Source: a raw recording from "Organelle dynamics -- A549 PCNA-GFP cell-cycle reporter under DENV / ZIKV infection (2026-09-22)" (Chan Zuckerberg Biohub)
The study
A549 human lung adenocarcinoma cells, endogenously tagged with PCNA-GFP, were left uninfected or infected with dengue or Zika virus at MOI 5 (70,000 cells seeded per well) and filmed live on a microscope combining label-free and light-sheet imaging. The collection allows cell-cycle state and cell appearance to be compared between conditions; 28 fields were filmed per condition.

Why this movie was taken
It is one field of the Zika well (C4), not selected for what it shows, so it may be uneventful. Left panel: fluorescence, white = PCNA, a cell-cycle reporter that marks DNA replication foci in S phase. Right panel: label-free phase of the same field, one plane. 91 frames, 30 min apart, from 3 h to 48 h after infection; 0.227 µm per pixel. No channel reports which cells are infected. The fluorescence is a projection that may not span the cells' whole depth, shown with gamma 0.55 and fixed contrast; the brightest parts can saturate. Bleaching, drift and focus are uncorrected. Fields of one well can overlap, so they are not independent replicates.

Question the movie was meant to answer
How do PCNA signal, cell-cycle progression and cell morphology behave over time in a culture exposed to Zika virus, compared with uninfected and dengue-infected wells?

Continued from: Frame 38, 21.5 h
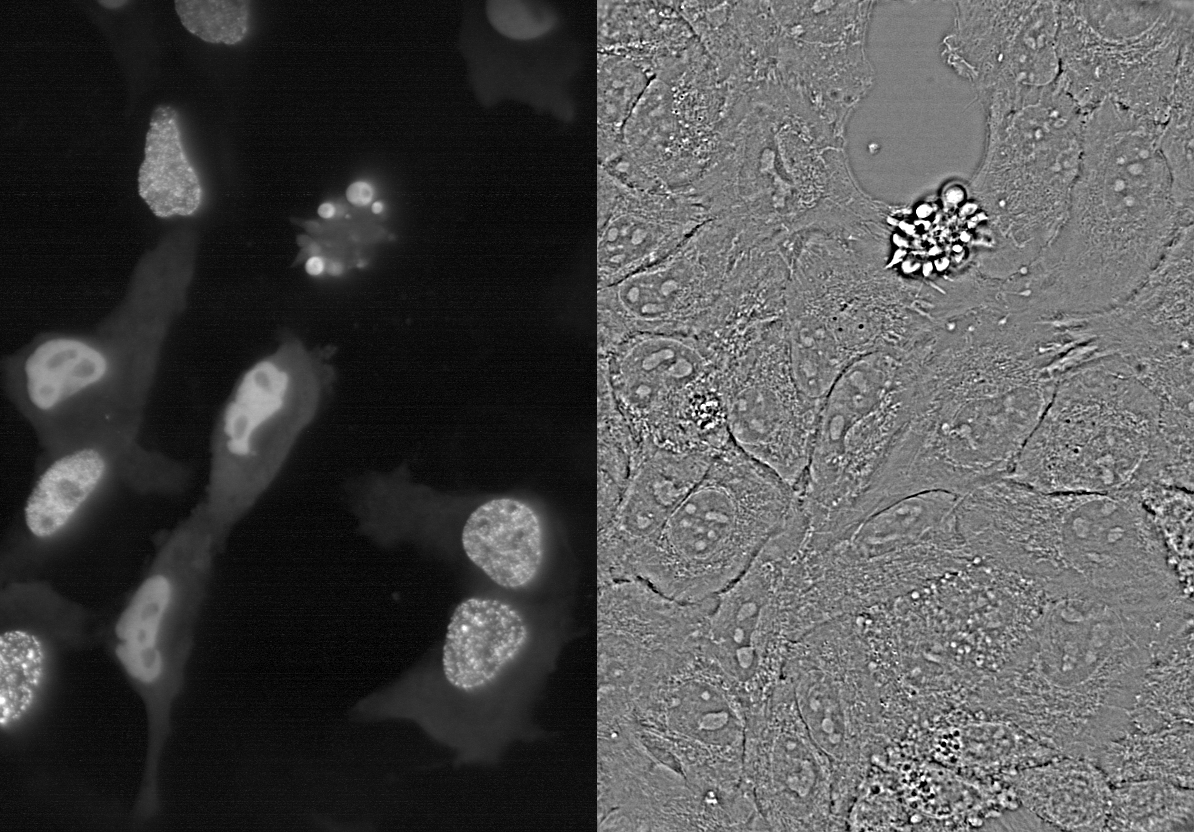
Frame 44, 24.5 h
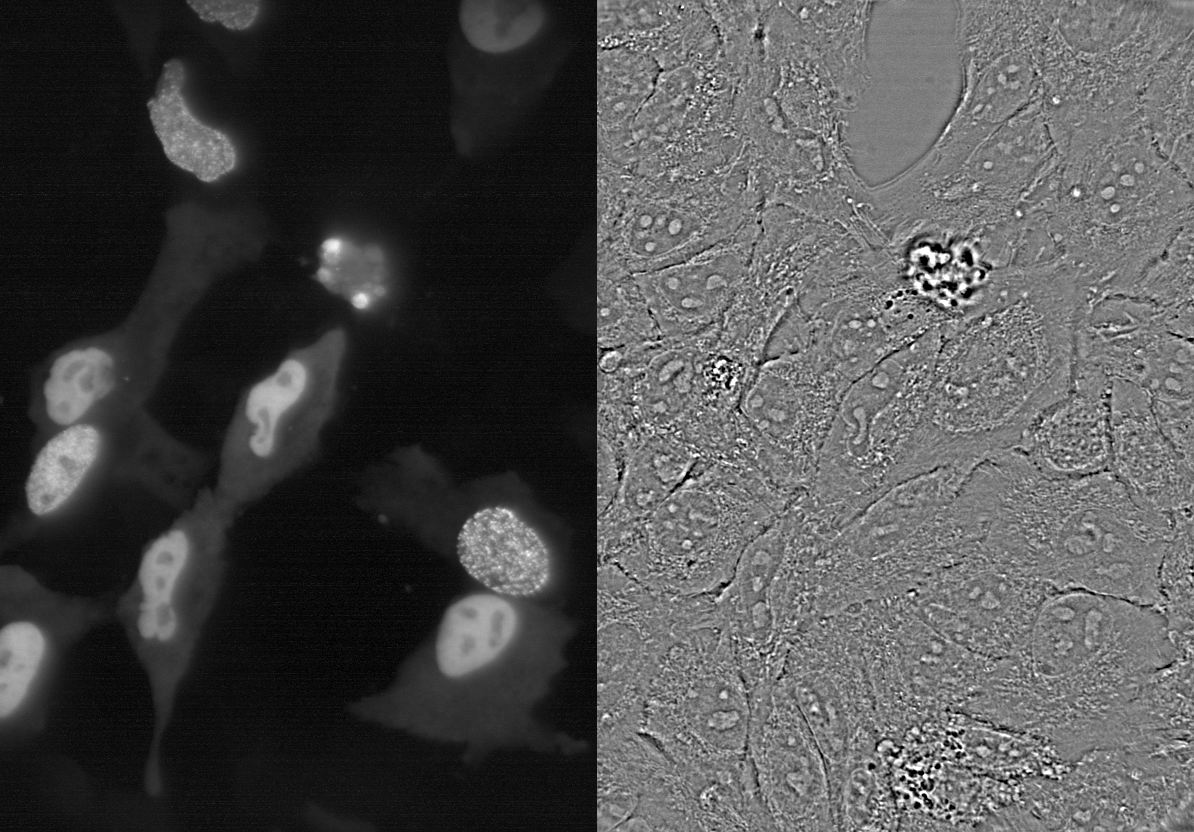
Two more cells finish copying their genomes, so S phase still runs to completion a day after virus exposure. In the lower of the lower-right sisters, PCNA gathers into a few large late-S clusters by 22.5-23.0 h, then becomes smooth by 23.5 h as clamps unload. The left-edge nucleus loses its coarse foci between 22.5 and 23.0 h. Both are probably now in G2. The upper sister sharpens its foci by 24.5 h, probably reaching mid S.

The younger daughters remain smooth 12 h after division, but the upper nucleus has become hooked and the lower is constricted again. This weakens my suggestion that the distortion was resolving; uneven reassembly or cell stretching could explain it.

An unlabelled cell at the right is spherical at 23.0-23.5 h and replaced by two adjacent cells by 24.5 h, probably daughters. Neighbours further close the gap while the corpse compacts, its PCNA-bearing bodies persisting. One granular cell above the vacuolated one looks smoother, so granularity need not signal dying, though focus may contribute.

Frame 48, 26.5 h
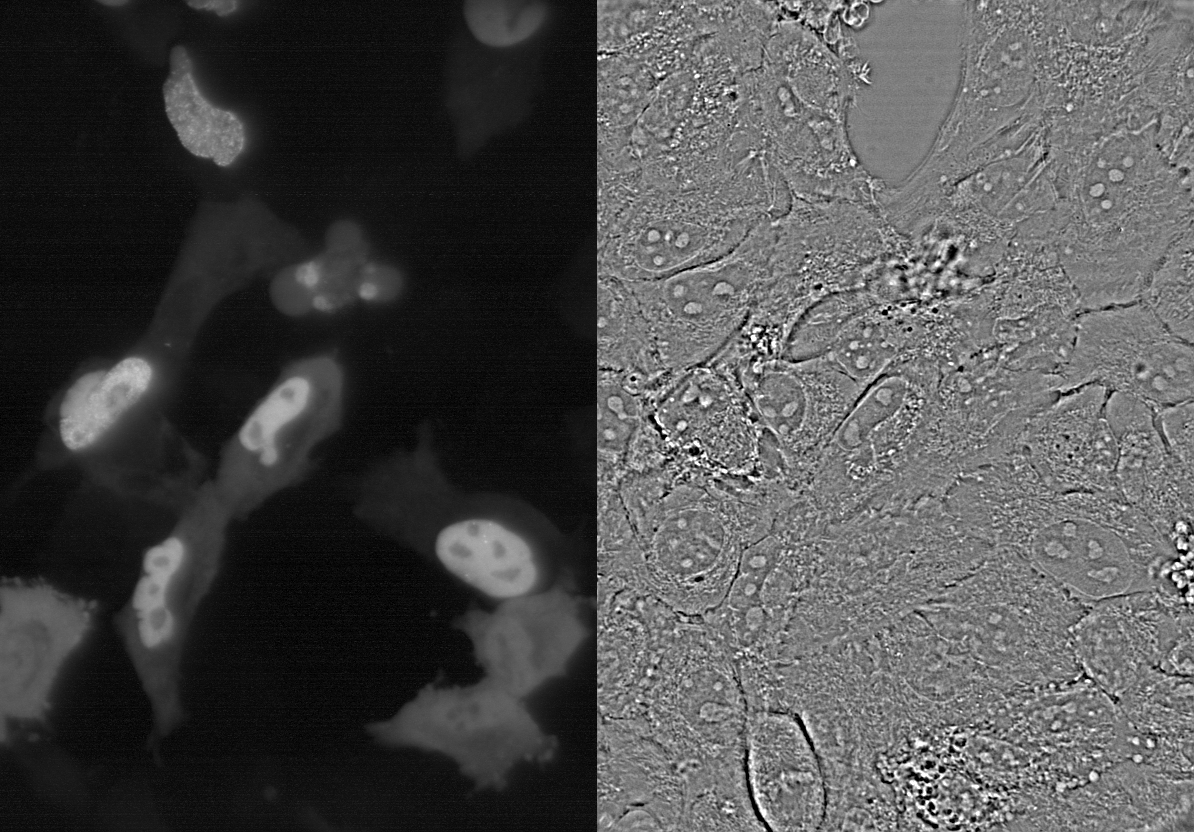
The culture completes a full cell cycle. The lower of the two lower-right sisters, born near 5.0 h, divides about 21 h later, close to A549's usual doubling time. Its nucleoli fade at 25.0 h, probably in prophase. At 25.5 h it is a sphere with PCNA dispersed, and two daughters are present by 26.0 h, so its G2 again lasted only about 2 h. The left-edge cell also rounds up and respreads, though only one product is in view, and an unlabelled lower cell rounds up at 26.5 h with what looks like a metaphase plate. The upper sister gathers PCNA into large late-S clusters at 25.5-26.0 h and is smooth by 26.5 h, giving an S phase of roughly 9.5 h.

Progress is uneven. The curved upper nucleus, replicating since 12.0 h, is still finely speckled after more than 14 h and has shown no late-S clusters. The younger daughters remain smooth 14 h after birth, a G1 longer than either sister's; their distorted nuclei or a lasting arrest could be linked, but neither is shown.

The corpse swells into dimmer PCNA-bearing lobes, perhaps late membrane failure. New blebbed clusters at the right and upper edges may be further deaths, and a cell around the overlapping left nuclei becomes granular. None of these identifies infection.

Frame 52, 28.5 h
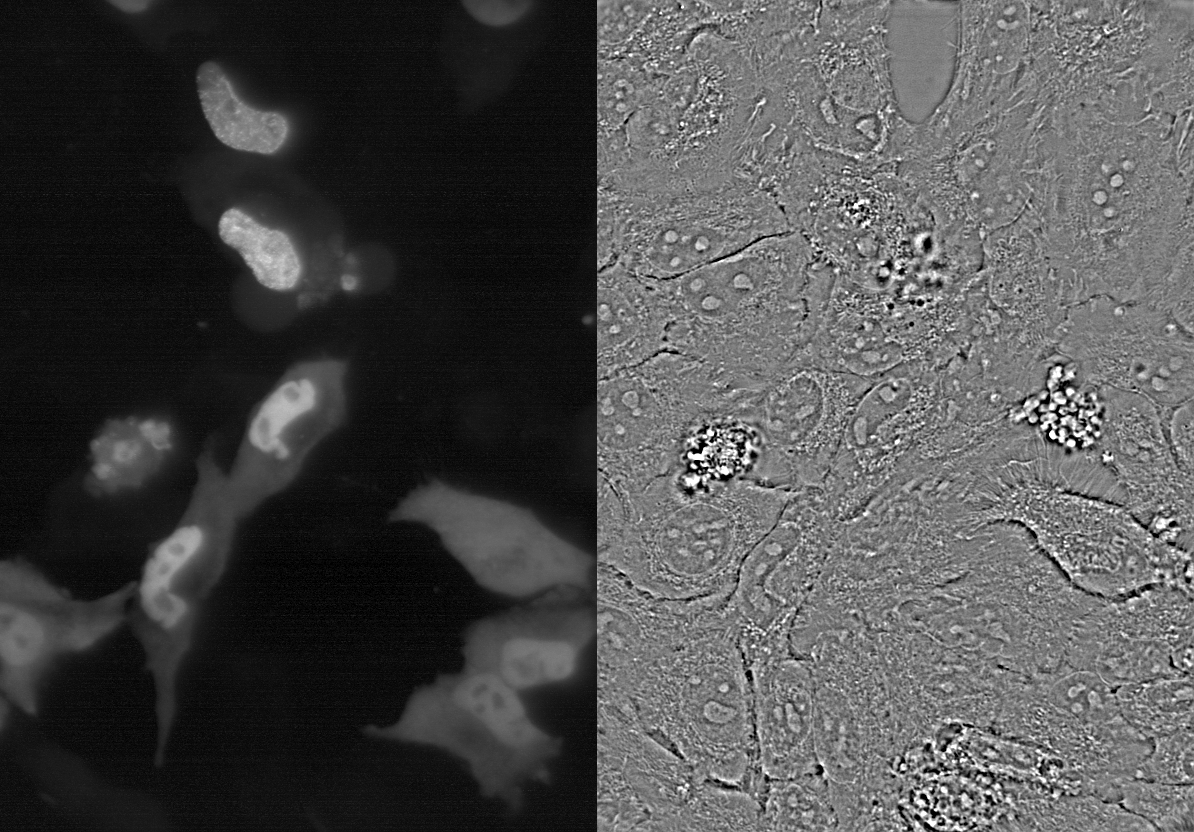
Two more cells die in apoptosis-like fashion while others keep replicating and dividing. At the left, one of the two overlapping PCNA nuclei belongs to the cell I called granular at 26.5 h. It is smooth and intact through 27.5 h; by 28.0 h the nucleus shrinks as the cell contracts and blebs, and by 28.5 h PCNA is split among irregular bodies. As in the first labelled death, there were no foci beforehand, so it died outside S phase; here granularity did precede death. An unlabelled cell at the right blebs at 28.0 h and collapses by 28.5 h. Deaths are accumulating, but virus cannot be assigned as the cause.

The other overlapping nucleus, the 9.5 h daughter that began replicating by 18.0 h, moves through its elongated cell toward the old corpse, keeping its foci, so replication sites persist during migration. In the curved upper nucleus, the foci weaken from about 27.0 h without first gathering into late-S clusters, so replication there may be fading rather than finishing.

The upper lower-right sister disperses PCNA through a contracting cell by 28.5 h, indicating mitotic entry after about 2 h of G2 and 23.5 h from birth. Its nieces re-import PCNA, while the distorted pair stays smooth 16 h after division.

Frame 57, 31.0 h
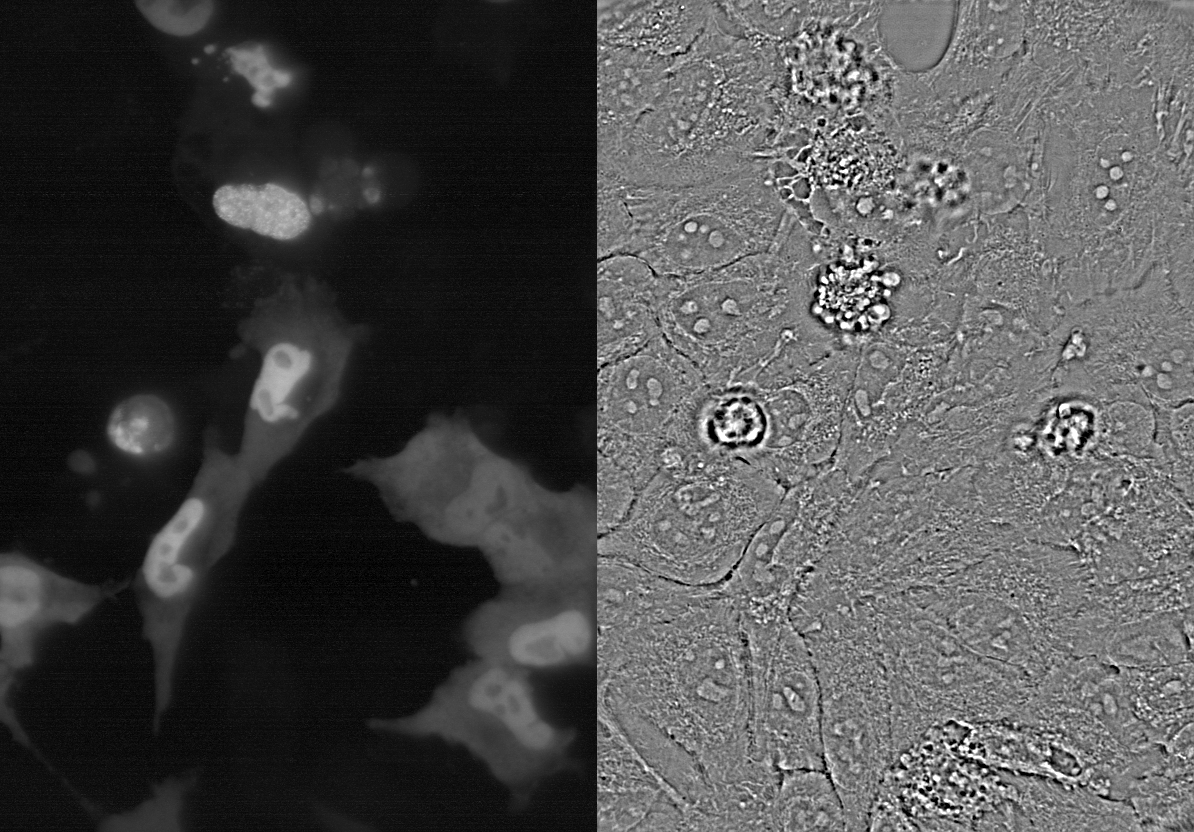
Cell death now reaches a cell with a long, apparently unfinished S phase. The curved upper nucleus, replicating since 12.0 h, keeps weak speckles through 29.5 h, dimmer than at 26.5 h but never as smooth as a G1 or G2 nucleus. By 30.0 h the nucleus has shrunk as the cell contracts and blebs, and by 31.0 h its PCNA lies in irregular bodies. It showed foci for about 17.5 h without the coarse late-S clusters seen in cells that finished, so stalled or fading replication is likelier than completion, though neither is proved. Death is therefore not confined to cells long outside S phase, as my first two cases suggested. An unlabelled cell near the old corpse also retracts and blebs at 30.5 h, then collapses; the upper distorted daughter spreads a ruffled lamella toward the vacated area.

Division still works: the lower-right sister splits by 29.0 h, about 24 h after birth, and both products respread, with PCNA only faintly nuclear at 31.0 h. The migrating nucleus keeps its foci, though its cytoplasm is granular and increasingly vacuolated. The distorted pair remains smooth, 18.5 h after division. The clustered deaths could reflect infection, but nothing here identifies it.

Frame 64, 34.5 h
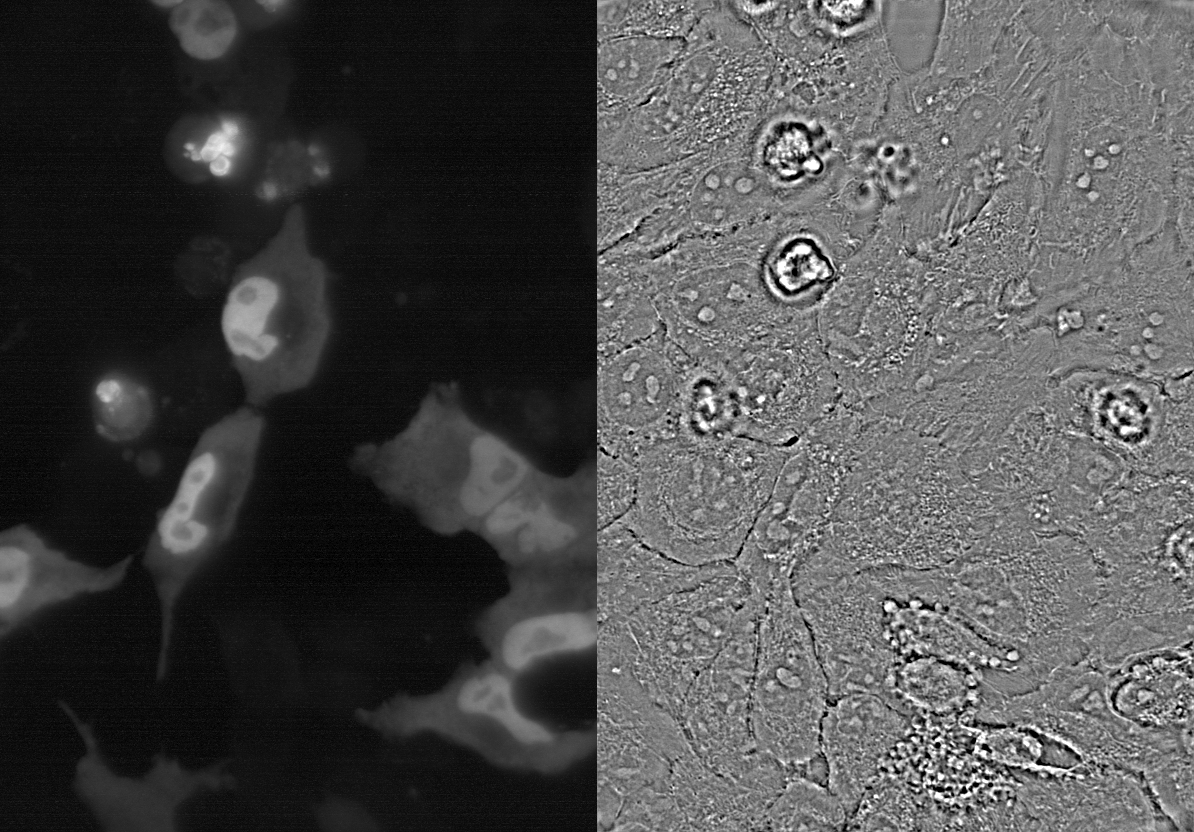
The migrating cell dies with its replication machinery apparently still engaged, the strongest case yet of death from S phase. Its PCNA remains finely speckled at 32.0 h, about 14 h after foci appeared, though the cell is retracting around its nucleus. By 32.5 h the cell has blebbed and its nucleus has collapsed, and by 33.0 h the clamp lies in irregular pieces and rounded bodies, which then draw into a compact cluster, consistent with apoptosis. Cytoplasmic granularity and vacuolation again came first. Replication stress, viral injury or light damage could be responsible; the reporter cannot separate them.

Survivors continue their cycles. The two products of the 29.0 h division concentrate PCNA in smooth nuclei, so import has recovered and they are probably in G1. Unlabelled cells still appear to divide: two rounded bodies lie side by side at the lower left at 32.5 h and have respread by 33.5 h, and a lower cell that contracts at 34.0 h is replaced by two adjacent rounded bodies by 34.5 h.

The distorted pair remains smooth 22 h after division, making prolonged G1 or arrest more likely. Its upper nucleus broadens as the sisters' contact narrows. The vacuolated lower cell still has not collapsed.

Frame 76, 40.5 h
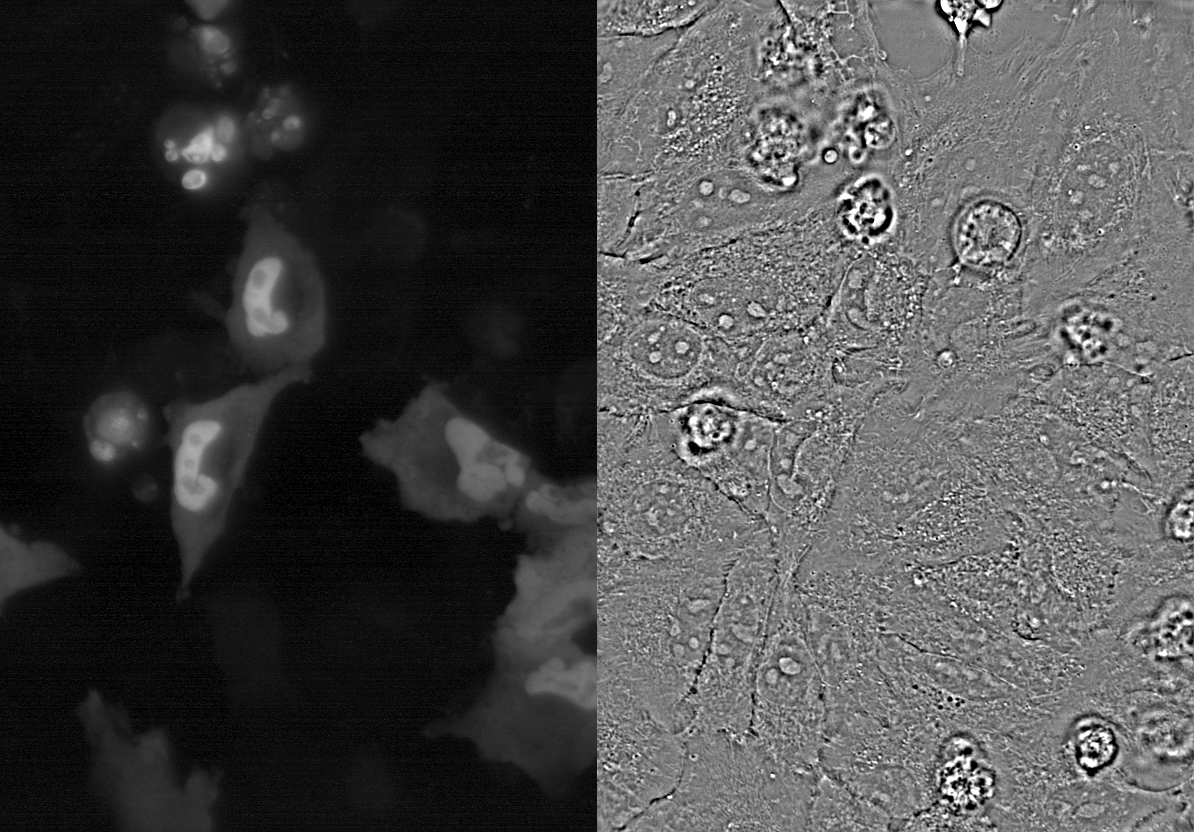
The labelled survivors show no replication: every nucleus that can be judged holds smooth PCNA, without foci. The distorted sisters are now 28 h past division, longer than the roughly 7-24 h G1s seen in an uninfected field, which strengthens the case for G1 arrest. On the right, the pair born near 29.0 h is within the 7-12 h G1s seen here, and the pair born near 26.0 h, at 14.5 h, is only slightly beyond, so delay is less certain there.

Both sisters' nuclei curve around a cytoplasmic zone that excludes PCNA, and a right-hand cell has a similar zone beside its nucleus. This suggests something bulky presses on them, beyond the uneven reassembly I proposed. In Vero cells, Zika gathers its RNA into large perinuclear replication factories [PMC5915449]; that such a structure indents these nuclei is a guess, and an enlarged Golgi or vacuoles could look alike.

Death spreads among unlabelled cells. A spindle-shaped lower cell and one at the right edge bleb and collapse by 36.5 h; the long-lived vacuolated cell finally contracts, collapsing by 40.5 h. An upper cell retracts, collapses by 39.5 h, then becomes spherical, perhaps swelling. Two adjacent rounded cells at 38.5 h respread, possibly after mitosis.

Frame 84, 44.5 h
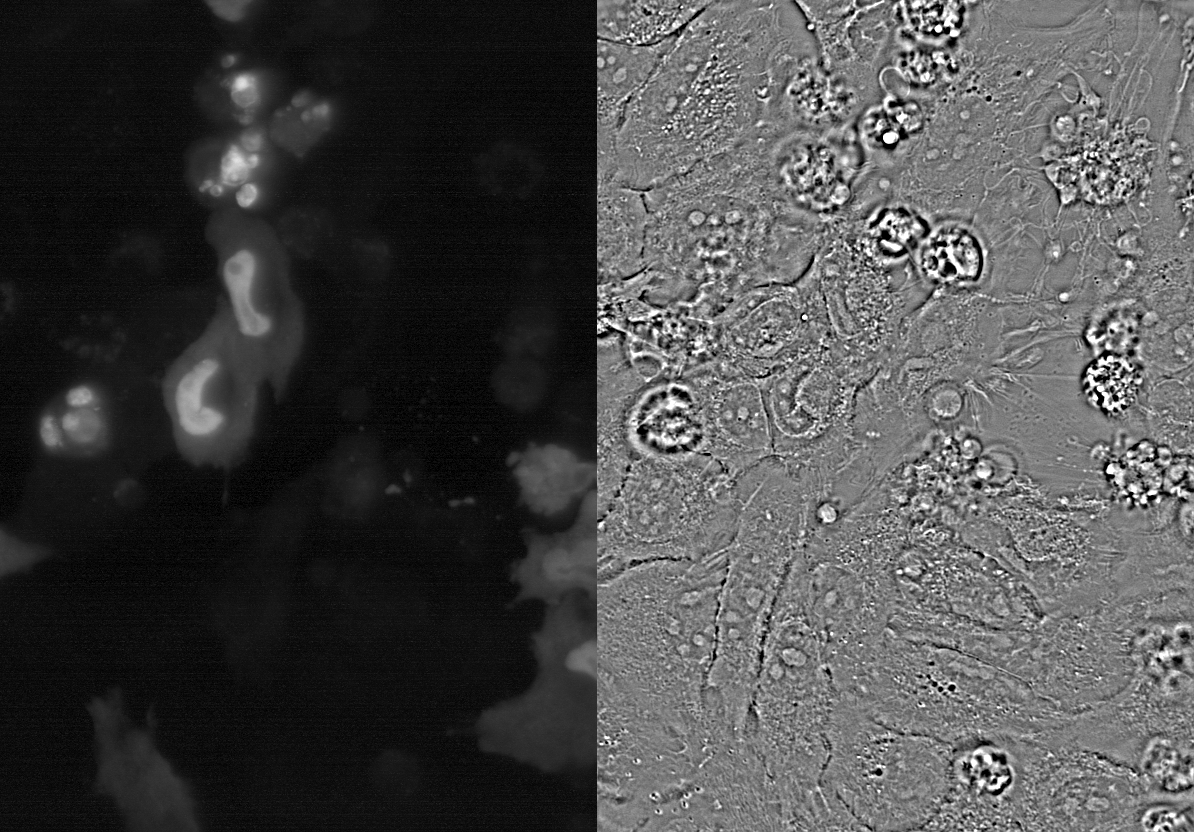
Death now outpaces visible replacement, and it takes another labelled cell. The spread right-hand cell, probably one born near 29.0 h, holds smooth PCNA and extends a pointed process through 44.0 h. By 44.5 h it has collapsed into a blebbed mass, leaving small PCNA-bearing fragments along its former footprint. It probably died in G1, about 15 h after division, without reaching visible S phase. Fast contraction and blebbing fit apoptosis.

Unlabelled cells follow: a central cell blebs and collapses by 41.5 h and disintegrates by 44.0 h, an upper-right cell retracts along fibres at 43.0 h, and others bleb at the left and right. The sheet opens up, and no division is clear. This accelerating loss would fit late Zika cytopathic effect. Uninfected fields filmed the same way are more crowded at this stage yet keep an intact sheet, so crowding or light alone is an unlikely cause; death signals passing between cells remain possible.

The distorted sisters survive 32 h after division, still without foci. The lower one draws in its tail and moves against its sister, so motility persists. Both nuclei remain bent around PCNA-poor zones, the upper one straightening, consistent with persistent cytoplasmic pressure.

